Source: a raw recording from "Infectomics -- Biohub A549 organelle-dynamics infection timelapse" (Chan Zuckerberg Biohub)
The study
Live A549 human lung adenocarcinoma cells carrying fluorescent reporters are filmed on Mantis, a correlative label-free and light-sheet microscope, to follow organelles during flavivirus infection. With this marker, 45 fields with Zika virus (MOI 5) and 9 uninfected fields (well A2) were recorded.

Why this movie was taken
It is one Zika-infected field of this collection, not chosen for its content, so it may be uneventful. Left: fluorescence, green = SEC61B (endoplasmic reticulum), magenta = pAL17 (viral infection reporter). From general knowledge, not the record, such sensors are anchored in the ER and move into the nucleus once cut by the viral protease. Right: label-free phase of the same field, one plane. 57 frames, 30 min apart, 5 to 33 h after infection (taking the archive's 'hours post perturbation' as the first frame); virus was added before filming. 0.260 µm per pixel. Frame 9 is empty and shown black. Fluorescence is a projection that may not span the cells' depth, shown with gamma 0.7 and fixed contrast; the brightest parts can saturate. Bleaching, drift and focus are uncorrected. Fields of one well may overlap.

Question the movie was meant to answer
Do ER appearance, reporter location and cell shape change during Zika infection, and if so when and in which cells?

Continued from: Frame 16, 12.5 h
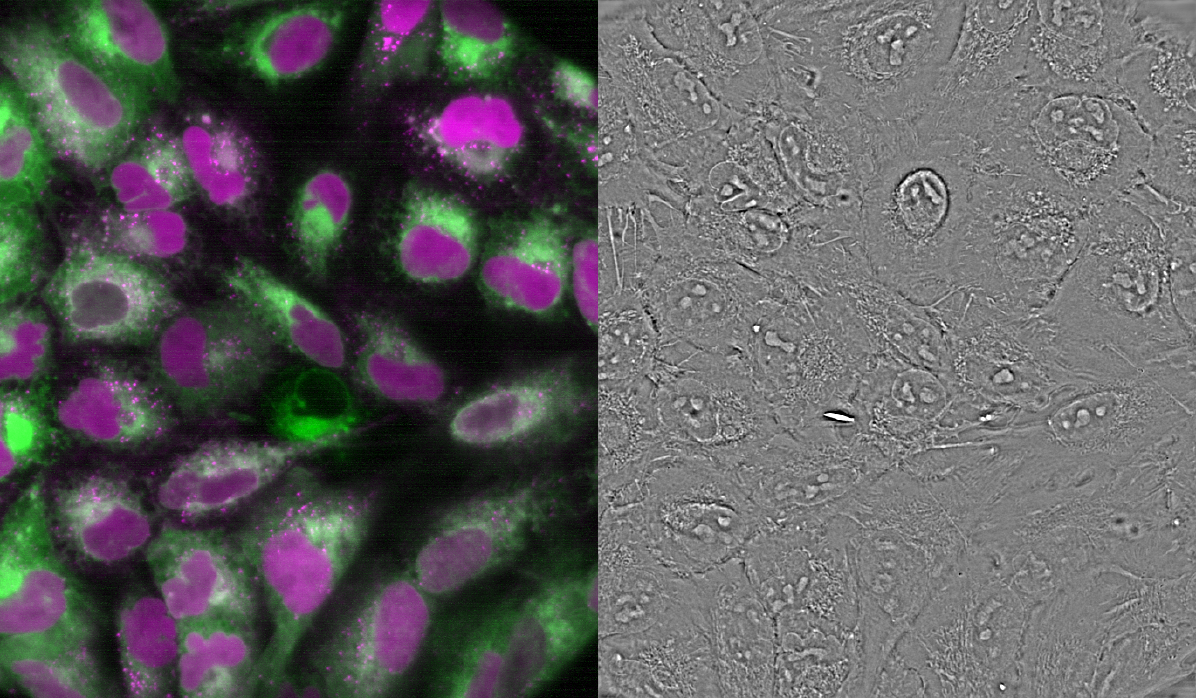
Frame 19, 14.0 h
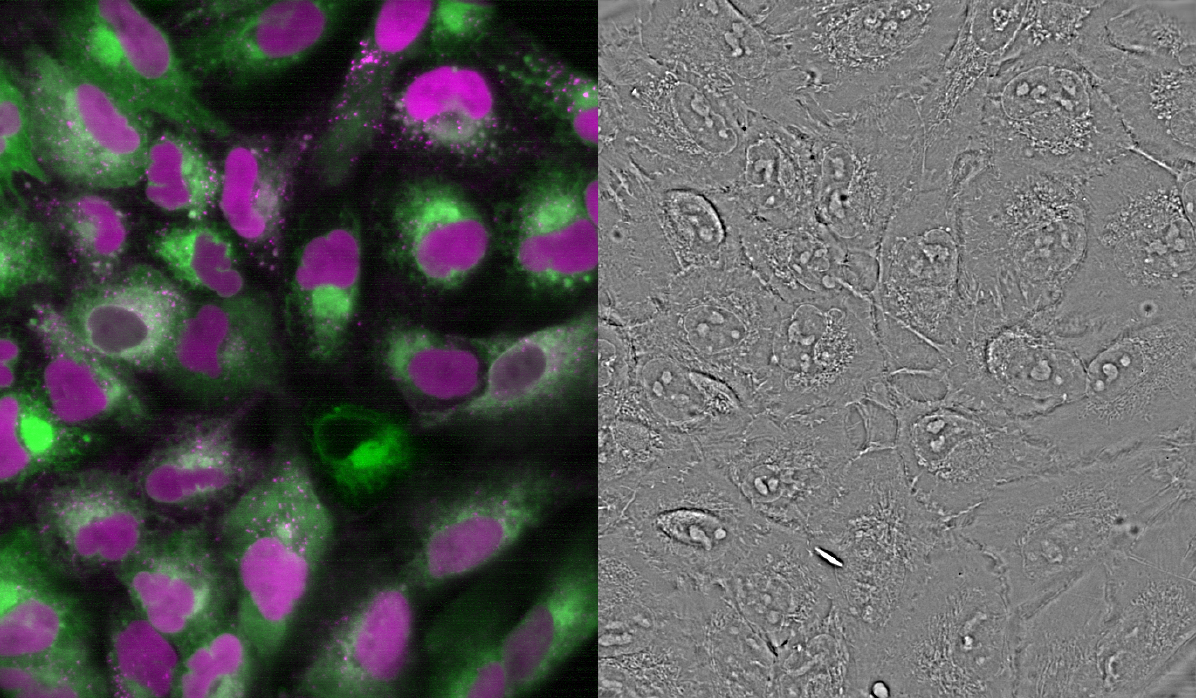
The ER in several interphase cells gathers into a denser mass beside the nucleus, while some nuclear hollows open out. In the upper central cell the deep notch is replaced by a compact SEC61B mass abutting a broader nucleus, so the ER cluster outlasts the notch. The kidney-shaped nucleus rounds to an oval by 13.5 h as its ER shifts to one side, which weakens nuclear shape as an infection sign. The pAL17-rich upper-right nucleus, however, still cups its ER, and the left-edge ball persists. In the pAL17-poor cell, coarse ER condenses into a bright mass by 14.0 h, so this ER change does not need the reporter, though the cell cannot report protease.

Reporter release keeps advancing: the typical nucleus now holds about four times as much pAL17 as its ER, because the ER continues to empty while nuclei stay bright. Uninfected nuclei remain darker than their ER, so ageing or bleaching of the reporter does not explain it.

Migration also deforms nuclei: the pAL17-poor cell's companion moves away, its nucleus stretching at 13.0 h, trailing a narrow tail at 13.5 h, then becoming lobed.

Two cells still keep pAL17 mainly in the ER, their nuclei at only half to two-thirds of the ER level. They are either later infected or uninfected, and a useful comparison if cleavage comes. No mitosis is clear.

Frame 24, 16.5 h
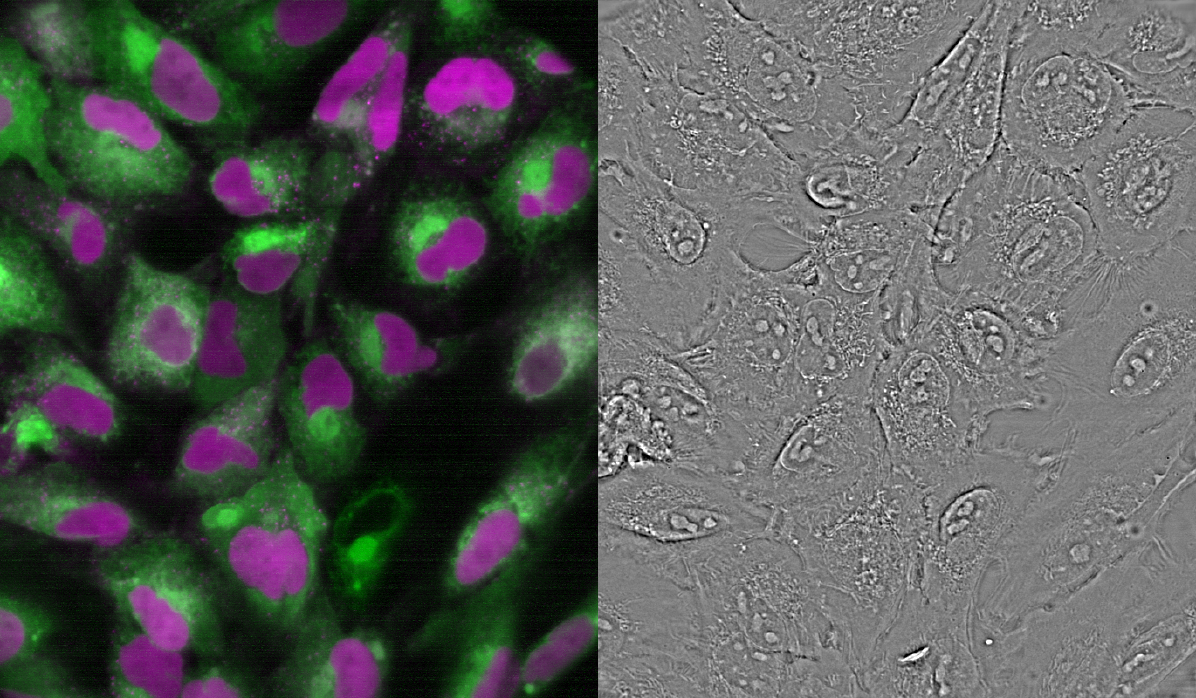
The ER masses beside several nuclei are now taking on a definite form, as expected of viral remodelling in cells that have already released their reporter. In the upper central cell, the compact SEC61B mass acquires a paler centre by 15.5 h and stays ring-like. The right-central cell's ER curls around a similar hollow from about 15.0 h, while its nucleus becomes indented; its nuclear pAL17 had risen well before, from half the ER level at 8.5 h to 1.5 times at 12.5 h. In other studies Zika reshapes central ER into a dense crescent around a paler perinuclear region rich in viral RNA (PMC7708840), and in A549 cells it clusters at the microtubule-organising centre (PMC13288479).

One of the two pale-nucleus comparison cells, at left, now follows the others. Its nuclear pAL17 climbs from about 14.5 h, equals the ER level by 16.0 h and exceeds it by 16.5 h, without visible division. Its ER loses reporter while SEC61B falls little, so real redistribution outweighs contraction or overlying ER, though the nucleus also indents. The right-hand cell stays pale, so timing differs by hours between cells.

At the left edge, the cell with the bright ER ball draws in by 16.5 h into a coarse, refractile body and its ER mass loosens without dispersing. It is too cropped to separate death from a passing contraction. Elsewhere, a pAL17-rich cell migrates up beside another, showing that motility persists.

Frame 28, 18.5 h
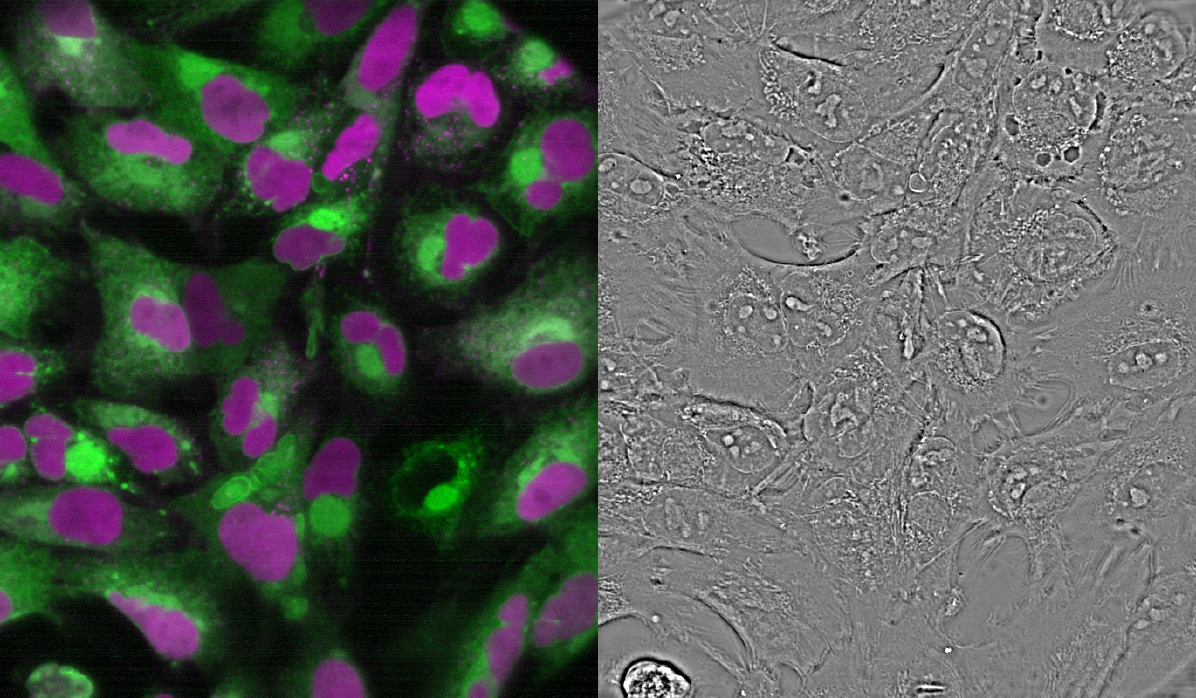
The latest cell to respond now releases its reporter, so the right-hand comparison cell times the steps well. Its nucleus, at about 0.6 of the ER level through 16.5 h, begins gaining pAL17 at 17.0-17.5 h and reaches about 1.2 by 18.5 h, when a dense SEC61B arc lies against it. It does not divide, and it spreads rather than contracts, so thickening explains the rise poorly. Viral protease cleavage is the best reading, with new reporter synthesis perhaps refilling the ER. The left comparison cell continues its gain, to about 2.5.

ER masses are also consolidating. The upper central cell has crept down to mid-field, and its hollow ring has filled into a compact ball by 18.5 h, so mass, ring and ball are stages in one cell. The right-central nucleus curls around its ER, and another nucleus below becomes deeply two-lobed around a new mass. Such shapes fit Zika's juxtanuclear replication compartment.

The horseshoe-nucleus cell at upper right shows rounded, vacuole-like bodies in phase by 18.5 h, possibly early cytopathic stress. At the lower-left edge a cell blebs into refractile beads at 17.5 h and becomes a swollen, granular body with patchy SEC61B and no clear pAL17-filled nucleus, probably the first death in view. The contracted left-edge cell has instead recovered: it lies flat again with a compact ER ball beside a lobed nucleus.

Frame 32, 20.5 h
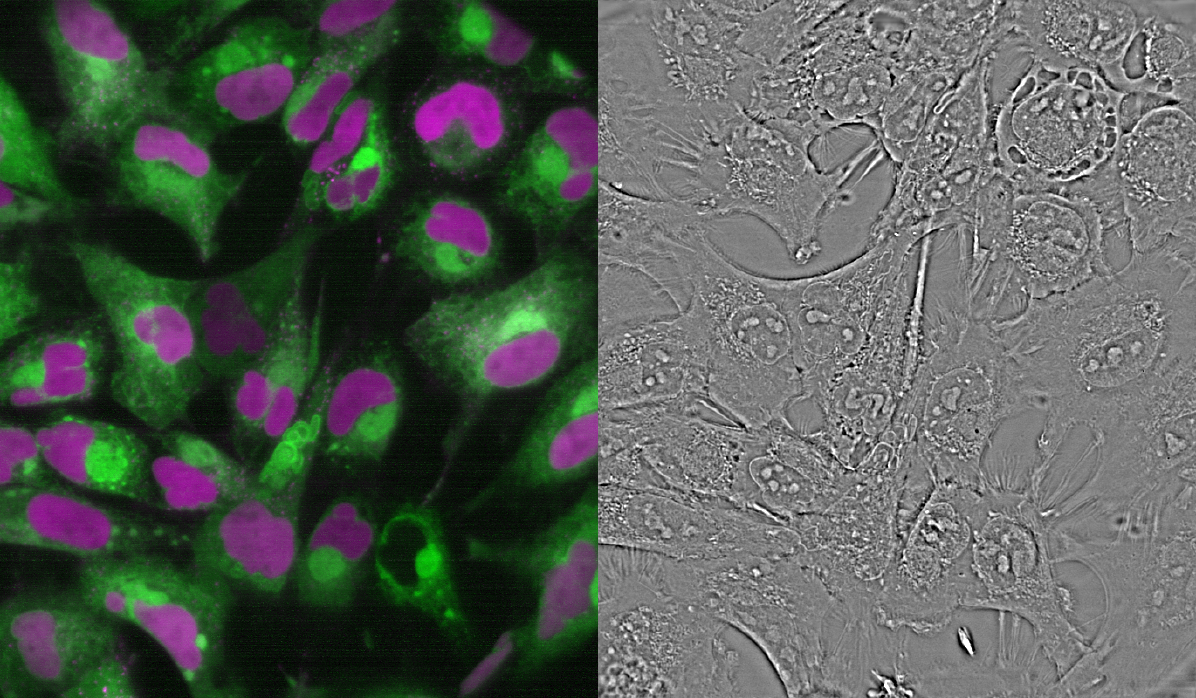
The dense ER masses are proving durable, which strengthens the case for infection. The right-hand comparison cell keeps both its nuclear pAL17 and its SEC61B arc, so its gain is sustained, as expected if viral protease keeps releasing reporter. The mid-field two-lobed nucleus becomes a single crescent cupping a compact ER ball by 19.0 h and stays so: the lobes were a fold, not fragmentation. The pAL17-poor cell keeps its dense ball beside a thin, beaded ER remainder, so this collapse does not depend on much reporter.

Damage is also clearer. The horseshoe-nucleus cell becomes ringed by vacuole-like bodies while its nucleus stays intact. Zika can swell the ER into vacuoles, but these lie beyond most SEC61B signal, so edge retraction is possible. At the bottom edge, a cell blebs at 19.0 h and breaks into refractile bodies by 19.5 h, probably dying by apoptosis, though it is cropped. Looped SEC61B-lined profiles in a slender central cell bunch up, either swollen ER or a folded process.

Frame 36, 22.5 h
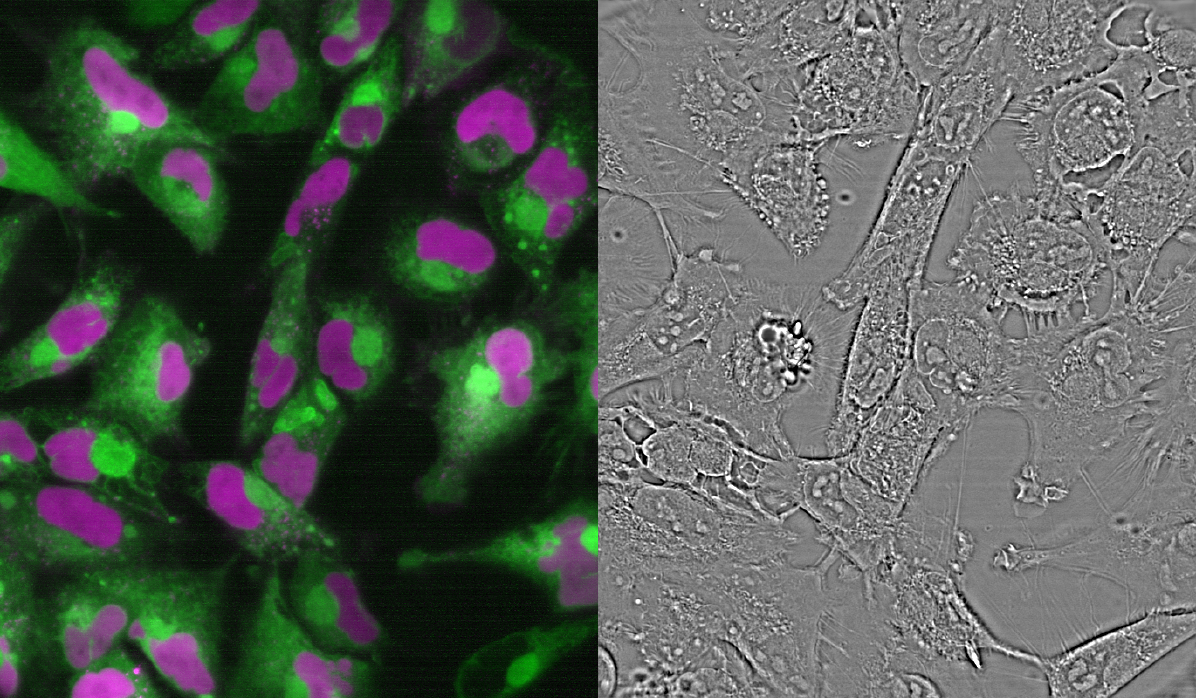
Compact ER balls now appear in more cells and can be followed in order. In the right-hand comparison cell, nuclear pAL17 has climbed steadily to about twice the ER level; its SEC61B arc compacts into a ball by about 21.5 h, and only then does its smooth nucleus bend and pinch into two lobes by 22.5 h as the cell contracts. Reporter release before ER compaction and nuclear deformation fits protease activity preceding a growing replication compartment; gathering at the centrosome may be how it forms. The upper-left cell has a similar ER ball by 21.5-22.0 h, and the right-central ER rounds up inside a crescent nucleus.

The mid-field cell with a crescent nucleus suddenly covers itself in large blebs at 22.0 h, yet by 22.5 h most have gone and its filled nucleus and ER ball are unchanged. Blebbing can therefore be a passing episode, probably of cortical contraction, rather than death.

The dim, lobed-nucleus cell at centre-left shrinks and is gone by 22.5 h. A refractile, blebbing body lies near its place, so it probably died, but a drifting dead cell is possible.

The "vacuoles" around the horseshoe-nucleus cell merged into larger clefts, then mostly closed, which favours edge retraction over ER swelling. The pAL17-poor cell respreads with its ball intact.

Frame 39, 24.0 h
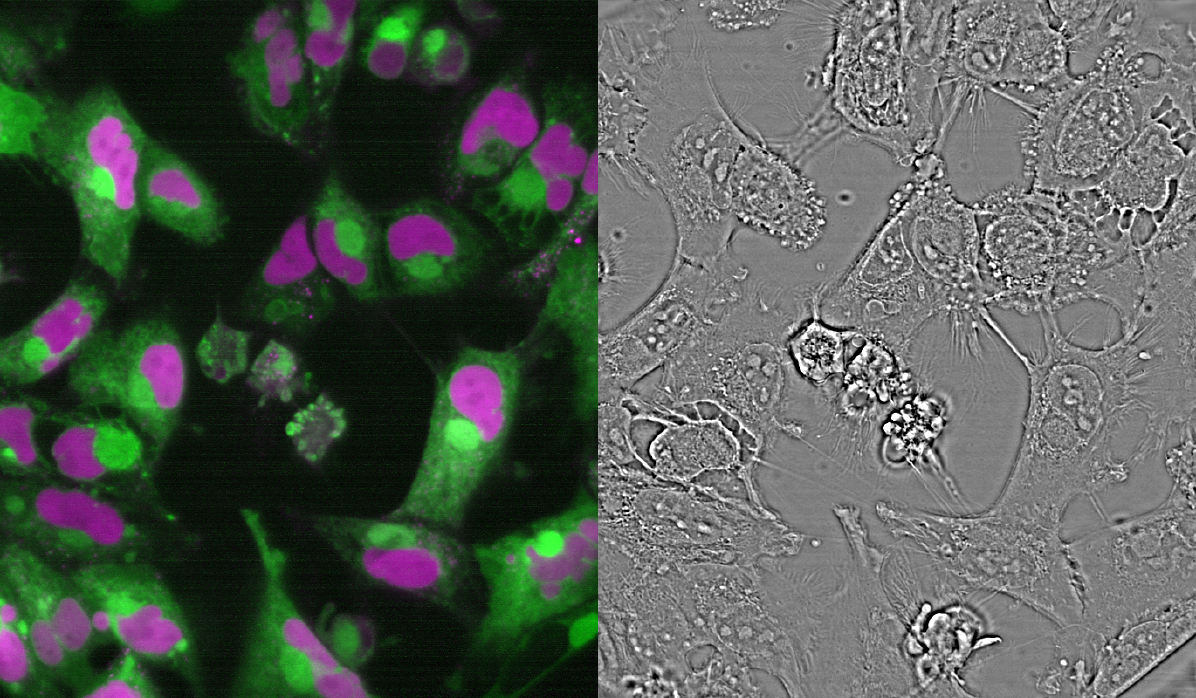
Infected-looking cells now begin to die in a cluster. Between 22.5 and 23.0 h, two touching mid-field cells, the slender one with looped ER profiles and its lower neighbour, collapse together into granular, blebbing bodies. Their nuclear pAL17 disappears, and only weak, mixed signal remains with SEC61B-rich blebs, so the nuclei probably lost their barrier or broke down. Bleb-covered shrinkage favours apoptosis, though lytic death is possible. The bodies then gather beside the earlier refractile one and stay shrunken.

Near the bottom edge a cell with a compact ER ball dies too. It is the original upper central cell, which showed the notch, mass, ring and ball in turn. At 23.5 h it still has a crescent nucleus beside the ball; by 24.0 h it is a cluster of refractile blebs, with nuclear pAL17 reduced to a trace and the SEC61B ball dimmer but still visible. Its reporter has probably leaked out as the nucleus failed, while membrane-bound ER lingered. Virus-induced death is likely, but stress from dying neighbours could contribute.

A compact ER ball does not set an immediate time of death. The right-hand comparison cell keeps its ball while spreading downward, and its pinched nucleus becomes broader again, so that pinching was reversible. The upper-left nucleus instead becomes multilobed around its ball. Other survivors still migrate.

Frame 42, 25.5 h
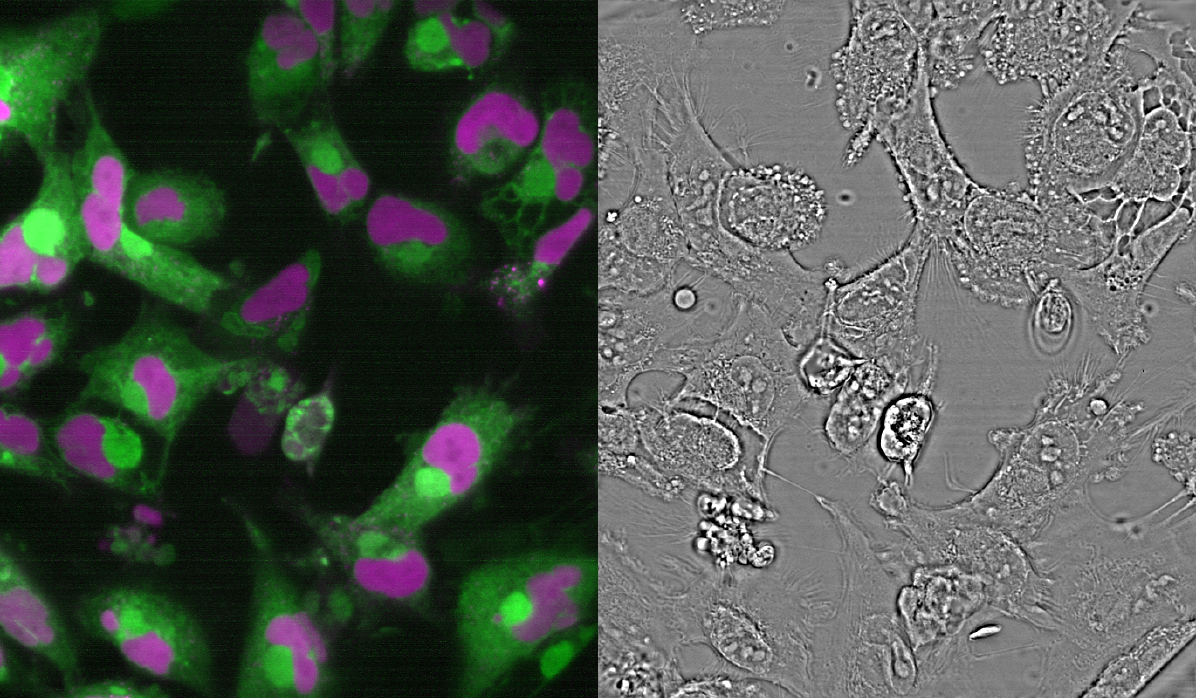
Death is spreading to cells beyond the first cluster. At lower left, a flat cell keeps its broad, pAL17-filled nucleus through 25.0 h, then by 25.5 h is a pile of refractile blebs, with only a small compact piece still rich in pAL17. Such rapid break-up with probable nuclear fragments favours apoptosis. It showed no prominent ER ball beforehand, so visible ER collapse is not a necessary prelude to death.

The earlier corpses keep changing: the lowest loses its blebbed outline, and beside another a smooth, pale pouch appears by 25.0 h, holding pAL17 but almost no SEC61B. Soluble reporter has probably filled a swelling bleb, perhaps the start of secondary lysis.

Survivors remain mobile. A cell with a large ER ball and lobed nucleus moves in at the left edge, and the mid-field ball cell leaves its companion, its crescent nucleus becoming two-lobed. Beside the horseshoe-nucleus cell, SEC61B strands border clear spaces, so ER swelling deserves reconsideration alongside edge retraction.

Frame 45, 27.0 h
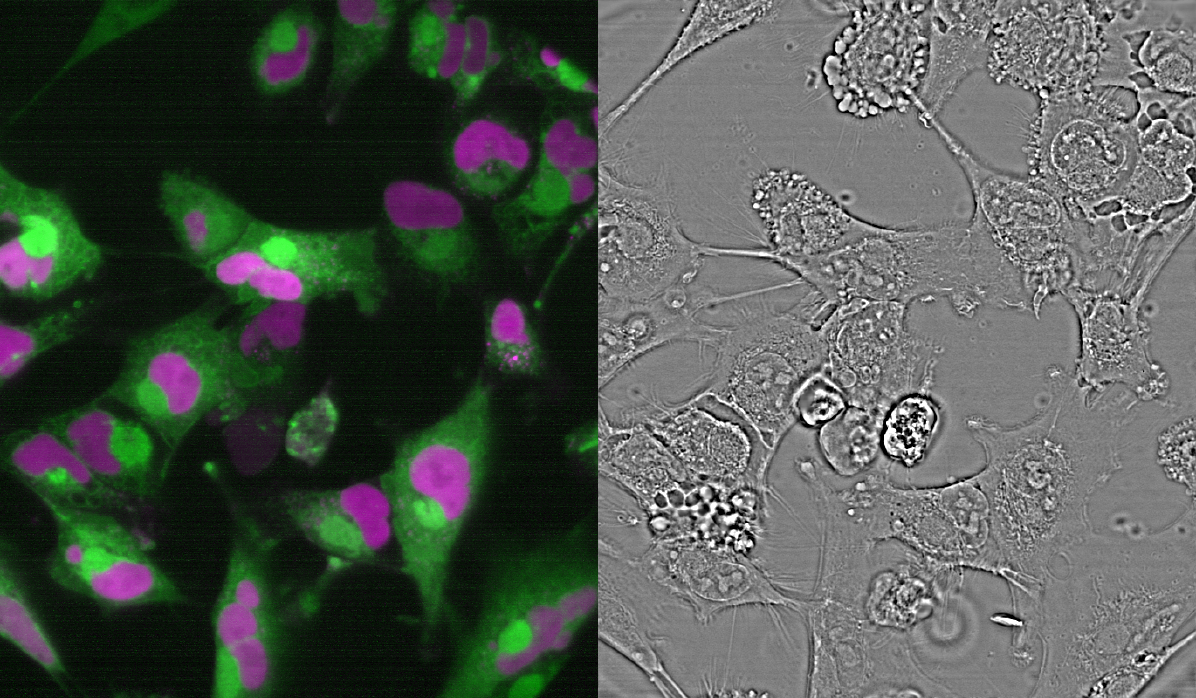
Survivors are losing contact with one another and contracting, yet none that stays in view loses its nucleus. The upper-central cell with an ER ball shows this best: it migrates upward through 26.5 h, then by 27.0 h rounds up within a ring of large blebs, tethered to a neighbour by a thin strand. Its crescent nucleus still holds pAL17, so this may be tension-driven retraction and cortical blebbing or early death; the next frames must decide.

Nuclear shape follows movement. The bright-ball cell swings round as it crawls across the field, folding its two-lobed nucleus at 26.0 h, and the bottom-central nucleus draws out into a chain of lobes. The ER balls meanwhile stay compact, as a stable replication compartment or centrosomal ER cluster might.

The lower-left corpse loses its pAL17-rich fragment by 27.0 h, and the pale pouch keeps dimming. Membrane failure and leakage probably explain both, though the fragment could have drifted off or been degraded. Closed SEC61B-lined loops persist mid-field.

